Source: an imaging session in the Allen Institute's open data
# Deep visual cortex in a mouse that brakes to answer

This mouse ran through most of a visual task, and it habitually stopped before licking to report that a picture had changed. It often stopped in time but licked too late, and it often stopped when nothing had changed. Its mistakes help to separate three things that in a skilled animal arrive together: a different picture, an abrupt halt and a drop of water.

A changed picture raised the response of excitatory neurons deep in its primary visual cortex by about half, whether or not the mouse reacted. A halt weakened them until the mouse was about to run again. During drinking their responses fell to roughly a quarter, but long stops without water did much the same. Braking hit hardest an unusual fifth of the population, which fired in the grey gaps between pictures and still signalled which picture had just gone.

## The circuit and the experiment

The 104 neurons lay 375 µm below the surface, probably in upper layer 5, near its border with layer 4. Layer 5 pyramidal cells combine visual input with feedback and signals of behavioural state, and send the result to other cortical areas and to subcortical targets. The calcium indicator GCaMP6f reported their activity 31 times a second. Calcium favours bursts over single spikes, so "firing" below means activity inferred from calcium.

The mouse, a four-month-old male, was head-fixed on a disc and free to run or stand. It watched one of eight photographs flash for 250 ms, with 500 ms of grey between flashes. The picture repeated, typically 15 times, and then changed. A lick 150 to 750 ms after the change earned water. Occasionally a flash was omitted. The pictures were familiar from ten earlier sessions. Five minutes of grey preceded and followed the hour-long task, and ten showings of a 30-second film ended the session.

The mouse ran for 79% of the task, and its median speed was 21 cm/s. It earned water on only 58 of 210 changes, but on another 58 it licked at the deadline or within 0.3 s after it. When already running, it braked for 63% of changes, against 19% of ordinary repeats and 29% of the few sham changes timed like real ones. Its speed halved by 0.29 s, whereas its first lick typically came at 0.75 s. Its legs showed that it saw more than its score suggests.

All measurements below come from this one session. Ratios compare activity with its usual level for the same picture after six or more flashes, unless stated otherwise. Ranges in brackets are 95% confidence intervals.

## A few cells identify each picture

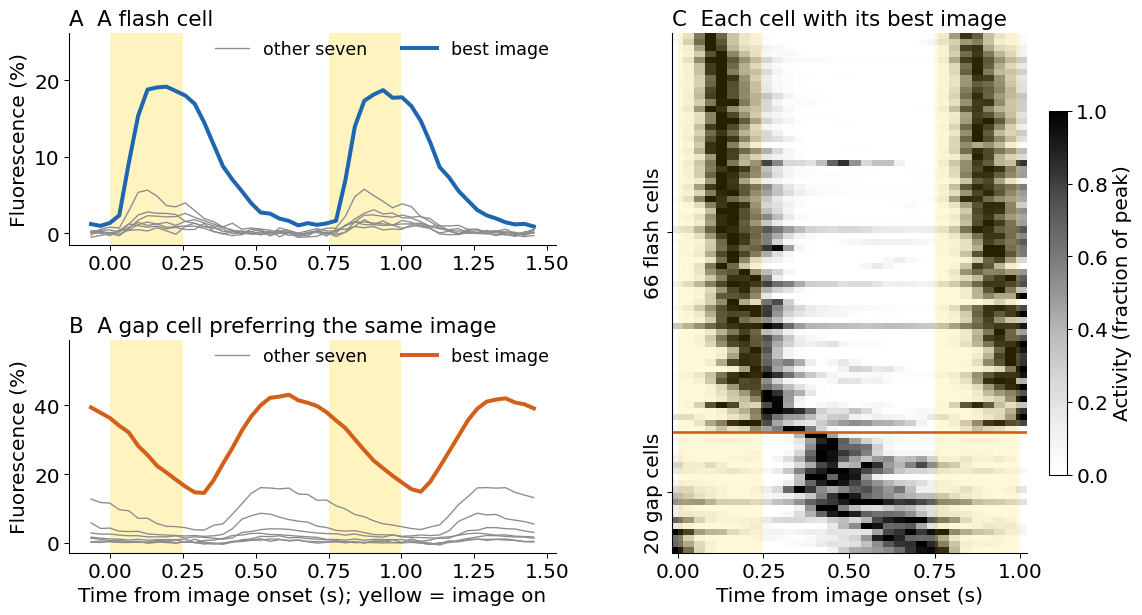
*Two cells that prefer the same picture fire in alternation (A, B). In C, each row is one cell, ordered using half of the trials and drawn from the other half.*

Sixty-six neurons (63%) fired mainly during the picture; call them flash cells. The more dependable ones reached half their peak at a median of 83 ms after onset, most between 69 and 116 ms. They were selective: the best of the eight pictures supplied 61% of a typical cell's summed response.

The work was unevenly shared. An average flash detectably activated about six of the 104 neurons. The median flash cell answered only 22% of flashes of its best picture, although 22 cells answered more than half. Ten neurons produced 58% of all activity during the task. Even so, the population's response to a single flash identified the picture 96% of the time on held-out trials, where chance is 12.5%.

Such sparse coding is expected. In the upper layers, familiar pictures evoke smaller and more selective excitatory responses than novel ones in this task (Garrett et al., 2020, eLife). Selective input combined with broad inhibition probably leaves only the best-matched cells above threshold.

## A fifth of the cells fire after the picture has gone

Twenty neurons (19%) fired mainly in the grey interval. These gap cells were loosely clustered: 39% of their nearest responsive neighbours were also gap cells, against 24% expected by chance. While their best picture was on the screen, their activity was only 6% of what followed it. Flashes pushed 17 of them below their level on the steady grey screen after the task. The gap after their best picture then lifted them to a median of about four times that level. Most fired intermittently, the median cell in 12% of its preferred gaps and the most reliable in 73%.

The grey was always the same, yet 17 of the 20 distinguished between the pictures that preceded it. The best picture supplied 53% of a typical gap cell's response, nearly the selectivity of flash cells. Two of the eight pictures were the favourites of 13 gap cells. The division into two groups was not absolute: at least five neurons fired during one picture and after another.

The circuit therefore kept a trace of the picture. Population activity about 250 to 530 ms after it vanished identified it 43% of the time, and gap cells alone managed 33%. Running, pupil size and gaze together gave only 14%. Calcium lingering from the flash probably supplies part of the 43%, but the trace was not simply a fading copy. Fresh rises in fluorescence alone gave 35%, and a readout trained on flashes scored just 23% in the gap.

The likeliest mechanism is rebound. A picture inhibits particular cells, or adapts particular inputs, and its removal tips the balance the other way, much as in an afterimage. This session cannot say whether that happens in the cortex or is inherited from the retina and thalamus. Electrical recordings in the same task also find neurons that are suppressed by pictures and active between them, more commonly in deep layers (Nitzan and Buzsáki, 2025, Science Advances).

## Gap cells fire in order, and the late ones bridge an omission

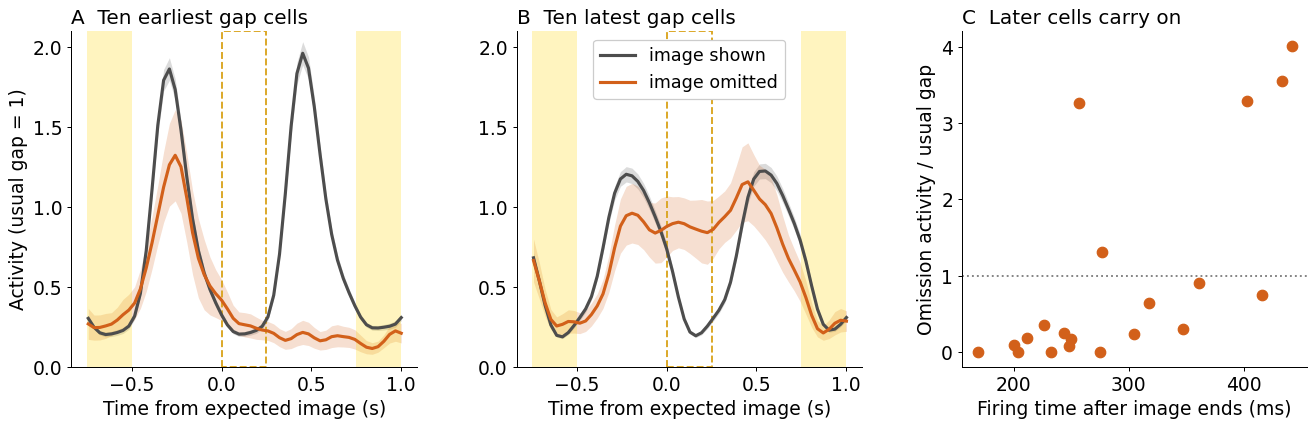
*Yellow marks pictures, and the dashed box marks the flash that was either shown or omitted. Shading around the curves is the standard error.*

Each gap cell had its own moment. The midpoints of their firing ranged from 170 to 440 ms after the picture ended, and their order was nearly the same in separate halves of the trials (rank correlation 0.89).

The 173 omitted flashes showed what ends this firing. As a group, the ten earliest cells stopped by themselves, falling to 0.24 (0.14–0.36) of their usual gap activity as the grey continued. They behaved as true offset detectors. The ten latest together carried on at 0.96 (0.69–1.28), so it is normally the next picture that cuts them off. A few of them faded, while three more than tripled their activity. The later a cell fired in ordinary gaps, the better it persisted through an omission (rank correlation 0.77). About a second after the last picture had disappeared, the population still identified it 34% of the time, or 21% without cells still bright from earlier firing.

There was little sign of a surprise signal. Only three of the 104 neurons fired significantly more during an omission than just before it, and two of these were among the latest gap cells, already rising beforehand. The flash after an omission evoked a modestly larger response, 1.17 (1.05–1.29) times the usual one, as a longer recovery would predict.

This agrees with Nitzan and Buzsáki, who found that firing in visual cortex ramps through an omission without marking the expected moment. VIP interneurons, which release pyramidal cells from other inhibition, also ramp between familiar pictures (Garrett et al., 2020). They could sustain the late gap cells, but that is a guess, and some other input would have to supply the picture preference.

## A changed picture is amplified even when the mouse ignores it

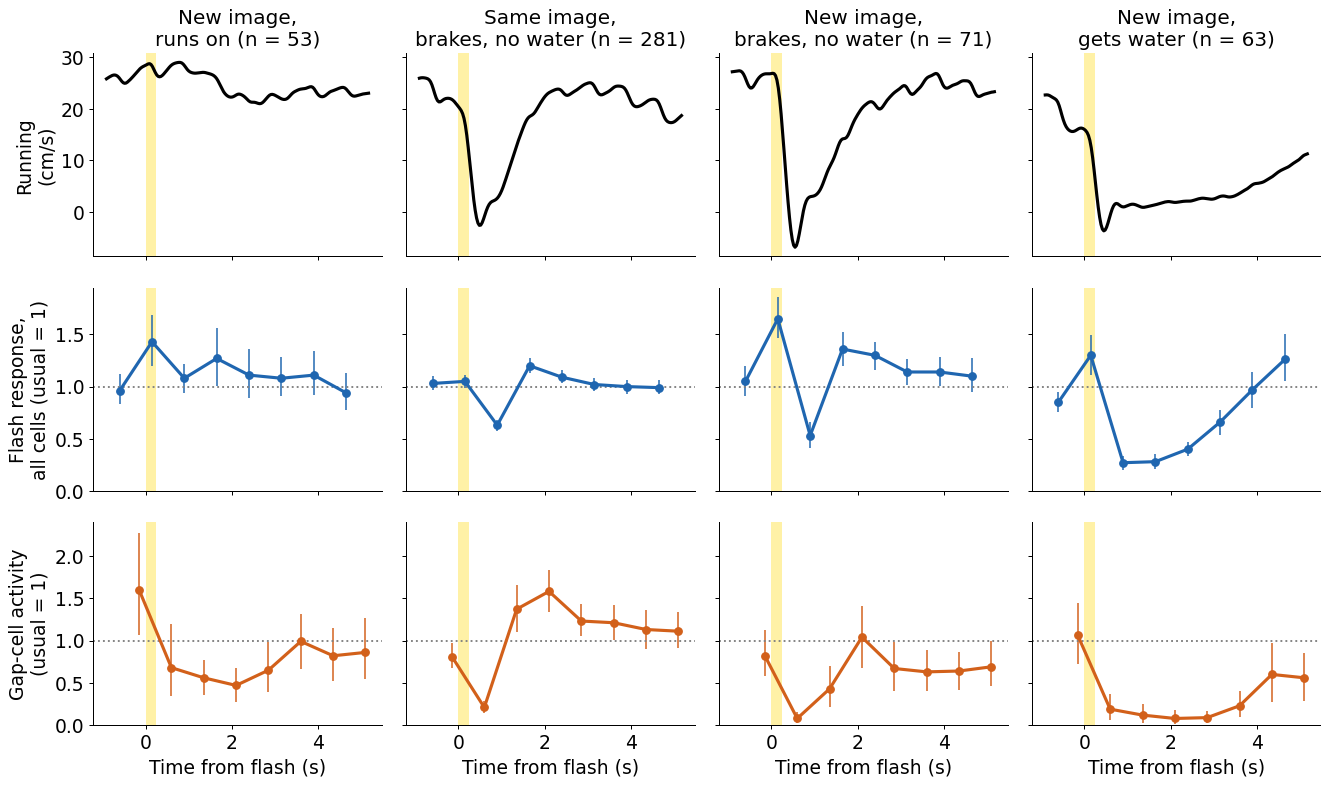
*Four kinds of event, aligned to the flash marked in yellow. "New" means different from the preceding picture. Each point is one flash or one gap, with its 95% confidence interval.*

The first flash of a changed picture evoked 1.46 (1.35–1.58) times the usual population response, and activated 8.3 cells instead of 6.0. Some other ways of reading the calcium signal put the boost at about twofold. On 53 changes the mouse ran on without braking or licking. The response was still 1.43 times the usual size, and by the second flash it was back to 1.08. Most of the adaptation thus took a single repeat.

The population identified the picture on 98% of ignored changes and on 97% of those where the mouse braked but got no water. Failures to respond were therefore not failures of the circuit to represent the picture. The boost was somewhat larger before those unrewarded halts, at 1.62. So was the response of the neuropil, the surrounding mesh of axons and dendrites (2.45 against 1.81 on ignored changes). That may reflect engagement, since ignored changes clustered in two spells of little licking. On rewarded changes, when the mouse had often slowed already, the boost was only 1.30.

Not every cell favoured the change. Three of the 26 most dependable flash cells gave only 0.2 to 0.6 of their usual response to the first flash and needed repetition to reach full strength. Gap cells leaned the same way. With the mouse running steadily, their activity over the first three gaps was 0.56 (0.38–0.77) of its later level. That build-up is tentative, since it weakened to 0.69 (0.37–1.10) when cells were chosen and measured on separate trials.

Recovery of picture-specific synapses from depression would explain the larger first response. Growth with repetition needs something else, perhaps inhibition that itself tires. Depressing and sensitising pyramidal cells are known to coexist in this cortical area, governed by different interneurons (Heintz et al., 2022, Nature Communications).

## Braking turns the circuit down

Averaged over all changes, the second flash evoked only 0.62 of the usual response, less than any later steady level. That looks like powerful adaptation. But the dip was absent when the mouse ran on, and it appeared without any change of picture when the mouse stopped by mistake.

On 281 occasions the mouse braked and licked at an unchanged picture, typically stopping for just under a second. The flash that preceded the halt evoked an ordinary response (1.05), so these false alarms were not prompted by a large spurious change signal in these cells. In the very next gap, gap-cell activity collapsed to 0.21 (0.14–0.29), and all 20 cells declined. The following flash evoked 0.63 (0.57–0.68) of the usual response, with 57 of the 66 flash cells reduced. As the mouse set off again, the flash response overshot to 1.20, and gap cells overshot too.

The dip needed neither licking nor the task. After lick-free halts in the task, the next flash evoked 0.49 of the usual response on the 18 occasions when the mouse was still stopped, and 1.19 on the 15 when it was moving again. During the film the mouse stopped 23 times without a single lick, and activity fell to 0.61 (0.41–0.84) of that evoked by the same scenes on other showings. In the task, the dip was just as deep on the halts with least sideways brain movement, and pupil area changed by only about 2%.

Gaze did matter, in an unexpected direction. When the eye stayed still during a halt, the next flash response fell to 0.48. When the eye moved, it was nearly normal, at 0.92. Eye movements therefore did not cause the dip. They may have masked it, by shifting the picture onto unadapted parts of the retina.

## The cells stay quiet until the mouse is about to run, with or without water

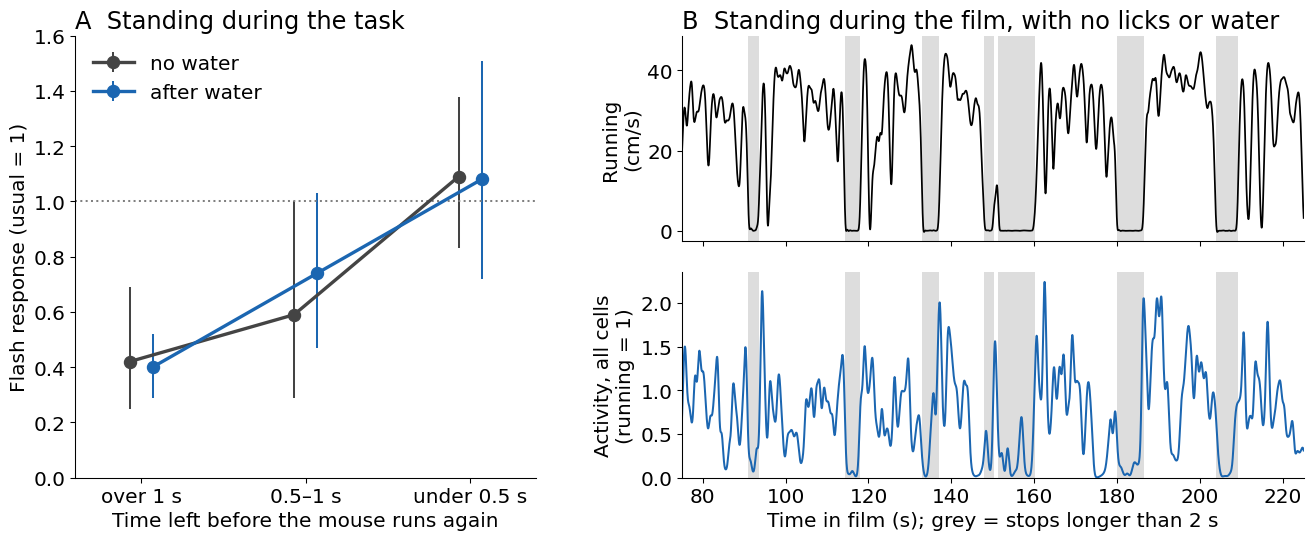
*A: flashes that came at least a second into a stop, with 95% confidence intervals. B: half of the film period.*

After the 63 rewards, five of them free, the next four flashes evoked 0.27, 0.28, 0.40 and 0.66 of the usual response. Recovery was complete by the fifth, about three seconds after the water. Gap cells stayed near a tenth of their usual activity for more than two seconds. Of the 86 flash and gap cells, 78 lost more than half their activity, and no neuron was significantly excited by reward. Identification of the picture fell from 96% to 76%. The eye stayed open, and the resting fluorescence of quiet cells held within 1%, which argues against a loss of focus.

That looks like an effect of reward, but water also kept the mouse standing, typically for 3.8 s. In the middle of a long stop, at least a second from either end, flashes evoked 0.40 (0.29–0.52) of the usual response after water. They evoked 0.42 (0.25–0.69) in the 16 such stops without water. In the last half second before the mouse ran again, responses were already back, at 1.08 with water and 1.09 without. The cells recovered ahead of the legs.

The film showed the same suppression with no licks or water at all. In the middle of nine stops longer than two seconds, activity was only 0.18 (0.11–0.30) of that evoked by the same scenes during running, and pupil area was 14% smaller. Drinking may add something, since gap cells were quieter in long stops with water than without (0.15 against 0.42). But water always followed a change of picture, which itself seemed to weaken them.

A plausible cause of both the brief and the long dips is the withdrawal of a running or arousal signal that returns just before movement. Cholinergic axons in visual cortex report whether a mouse is running more than how fast, and stimulating them strengthens responses in layer 5 but not in layer 2/3 (Yogesh and Keller, 2024, eLife). Gap cells, firing without a picture to drive them, may depend most on such support. The speed of their collapse, within about half a second of braking, would equally fit active inhibition linked to the movement. Neither input was measured here.

## Grey screen and film bring out different cells

When the task ended, the median flash cell dropped to 8% of its task activity, whereas the median gap cell stayed at least as active as before. That was not a fixed liking for grey. In the grey before the task, the median gap cell showed only about 30% of its task activity. Gap activity then doubled from the first quarter of the task to the last, as the pupil widened, while flash responses held steady.

Two gap cells erupted, reaching more than 30 times their task average between 5 and 45 s after the last flash, and then declining. The transition happened only once, but it may be a slow rebound from an hour of flashes.

The film drove repeatable responses in 79 of the 104 neurons. They included 14 of the 18 that had been neither flash nor gap cells, each of which had responded to no more than 1% of flashes. Activity in the task predicted activity in the film only weakly (rank correlation 0.27). The second most active neuron of the task fell to 1% of its former level. The mouse ran faster and had a wider pupil during the film, which may have raised activity overall but cannot explain responses tied to particular scenes.

Most of the apparently idle cells were therefore working visual neurons, although cells that never fired would have gone uncounted. They probably needed motion, or some feature missing from the eight pictures. Whether long training had also suppressed their responses to those pictures cannot be told from one day.

## What this circuit passes on

In this mouse, deep visual cortex carried two alternating messages: a fast, accurate report of the picture on the screen, and a weaker, staggered report of the picture just removed. The second looks like the memory that change detection requires, but nothing here shows that the mouse used it. It was far less accurate than the first, and the gap cells nearly fell silent when the animal braked. The one-flash boost to a changed picture is the simpler candidate for the signal that guides behaviour, although the mouse often let it pass.

The animal's own actions moved these cells at least as much as the change it was trained to detect. What looked like deep adaptation after a change, or suppression by reward, was largely the cortex of a mouse that had stopped running.

